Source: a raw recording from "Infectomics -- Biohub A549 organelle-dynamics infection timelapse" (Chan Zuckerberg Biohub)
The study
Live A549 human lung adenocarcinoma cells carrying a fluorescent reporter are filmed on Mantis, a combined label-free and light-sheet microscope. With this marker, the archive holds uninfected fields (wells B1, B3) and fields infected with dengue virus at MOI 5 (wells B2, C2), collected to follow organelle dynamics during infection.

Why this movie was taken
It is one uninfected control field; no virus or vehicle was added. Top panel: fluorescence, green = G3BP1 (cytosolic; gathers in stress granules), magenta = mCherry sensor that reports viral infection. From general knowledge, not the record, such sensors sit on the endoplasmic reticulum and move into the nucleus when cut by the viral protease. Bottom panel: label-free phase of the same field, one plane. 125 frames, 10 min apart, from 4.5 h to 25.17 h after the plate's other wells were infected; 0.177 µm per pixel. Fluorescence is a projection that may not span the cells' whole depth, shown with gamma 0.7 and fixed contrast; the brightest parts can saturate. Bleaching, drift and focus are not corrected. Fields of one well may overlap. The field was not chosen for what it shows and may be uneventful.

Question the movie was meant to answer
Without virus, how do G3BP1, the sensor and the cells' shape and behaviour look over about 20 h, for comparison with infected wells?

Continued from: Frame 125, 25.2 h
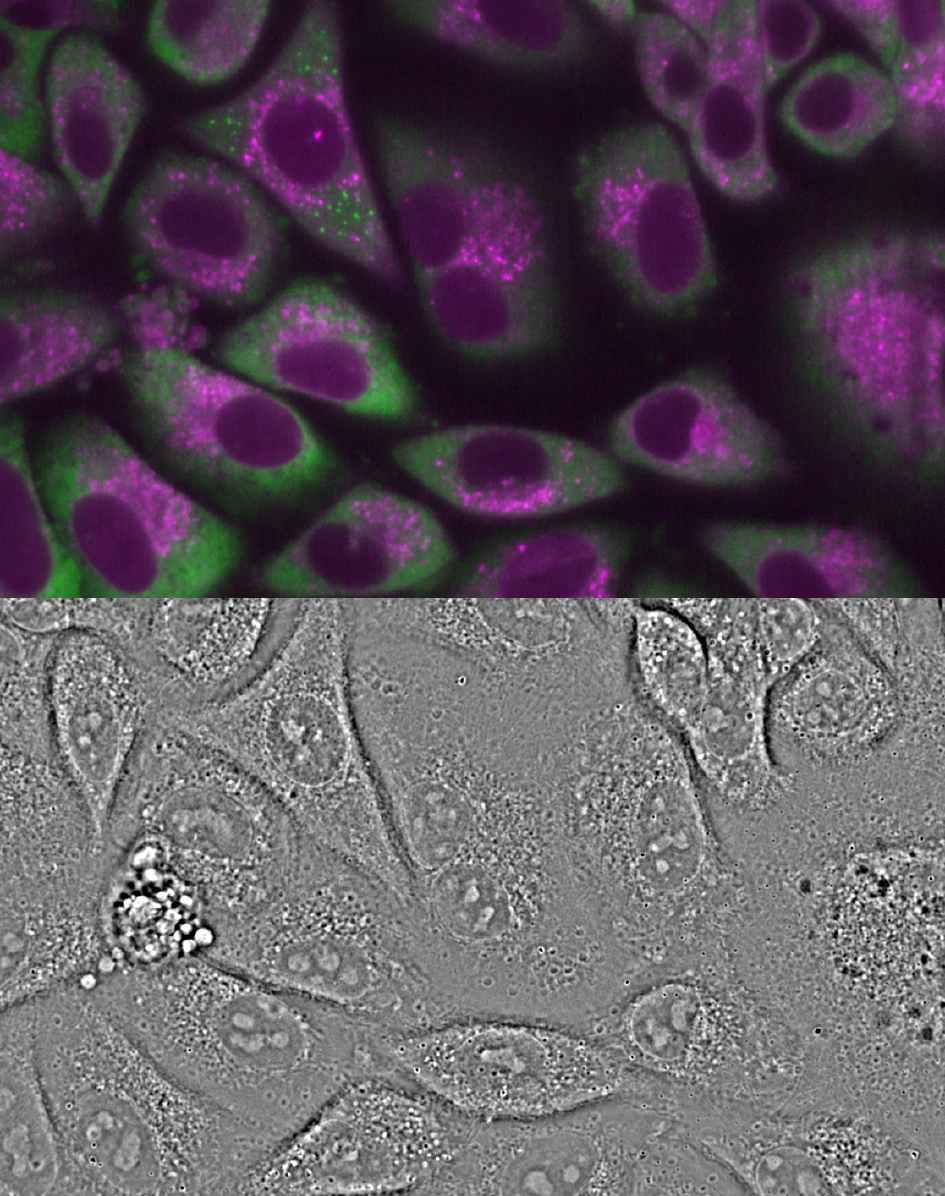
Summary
This A549 sheet grows and turns over without virus. G3BP1 stays diffuse in interphase cytoplasm, while the sensor marks cytoplasmic puncta, probably lysosome-like, and faintly fills nuclei. Mitosis mixes both reporters when the nuclear envelope breaks down; as nuclei re-form, they exclude G3BP1 and recover baseline sensor. Divisions span much of the movie: the central cell (8.5–9.2 h), the open-edge cell (9.5–10.3 h), two further cells (10.7–11.3 and 12.5–13.3 h), the centre-left cell (15.7–16.5 h) and the cell beside the compact pair (21.0–21.3 h). Daughters re-spread within tens of minutes, often with puncta first on the sides away from the sister, probably around inherited spindle poles. The central sisters appear to merge again by 10.8 h. The open substrate, about 1,500 µm² at 4.5 h, is nearly covered by 10.8 h. The large right-hand cell fills and empties vacuoles repeatedly, keeping only small ones by 25.2 h. A left-margin cell contracts at 22.3 h and fragments by 22.7 h, probably by apoptosis; neighbours close the gap. From 23.7 h, one spread triangular cell gathers G3BP1 into persistent foci.

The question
The movie answers much of it. Without virus, G3BP1 is usually diffuse and the sensor cytoplasmic and punctate with a weak nuclear baseline (4.5, 9.2, 12.7 h). The median nuclear sensor stays near 0.6–0.7 of the perinuclear signal throughout, whereas in one infected field of the same plate it rises from about 0.7 to 2.7. Exceptions define the control's background: mitotic mixing (12.5–12.7 h), death (22.3–25.0 h), one intranuclear sensor focus that becomes compact and bright (11.2–25.2 h), and G3BP1 foci in the same cell (23.7–25.2 h). Isolated cells with G3BP1 foci also occur in another control field of this well, so such foci alone do not mark infection. Apparent nuclear signal at 16.8 h reflects sampling depth, because it reverses at 17.0 h while phase stays still. Cells remain mostly spread, divide and become crowded. One field cannot give event frequencies, and depth changes and uncorrected bleaching prevent reliable intensity trends, notably for G3BP1, whose signal falls through the movie.

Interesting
1. The large cell's vacuoles repeatedly fill and empty (6.7, 7.7, 13.0, 14.3, 18.3–19.7 h). This could be macropinosome or endolysosome fusion and fission with ion-driven water flux. I am confident of the remodelling, but not of its regularity or compartment. Fluid-phase dextran, LAMP1 or Rab5 markers and PIKfyve or V-ATPase inhibition would test it.

2. The central sisters are separate at 9.2 h, but the G3BP1-poor cleft between them fills at 10.3–10.8 h, and their nuclei stay paired from about 11.3 h to the end. Late furrow regression has probably made a binucleate cell. A thin membrane could be hidden. A membrane dye, three-dimensional imaging or photobleaching across the pair would decide.

3. Refractile droplets decline: roughly 215 ring-like droplets at 4.5 h, 60 at 16.8 h and 35 at 25.2 h, with a similar direction in two other fields of this well. Cells may be consuming lipid as they grow, which matters because dengue is reported to trigger lipophagy (PMC8175637). I am fairly sure of the decline and less sure of its cause; focus and cell movement contribute. BODIPY staining in focal stacks, with lipase or autophagy inhibitors, would test it.

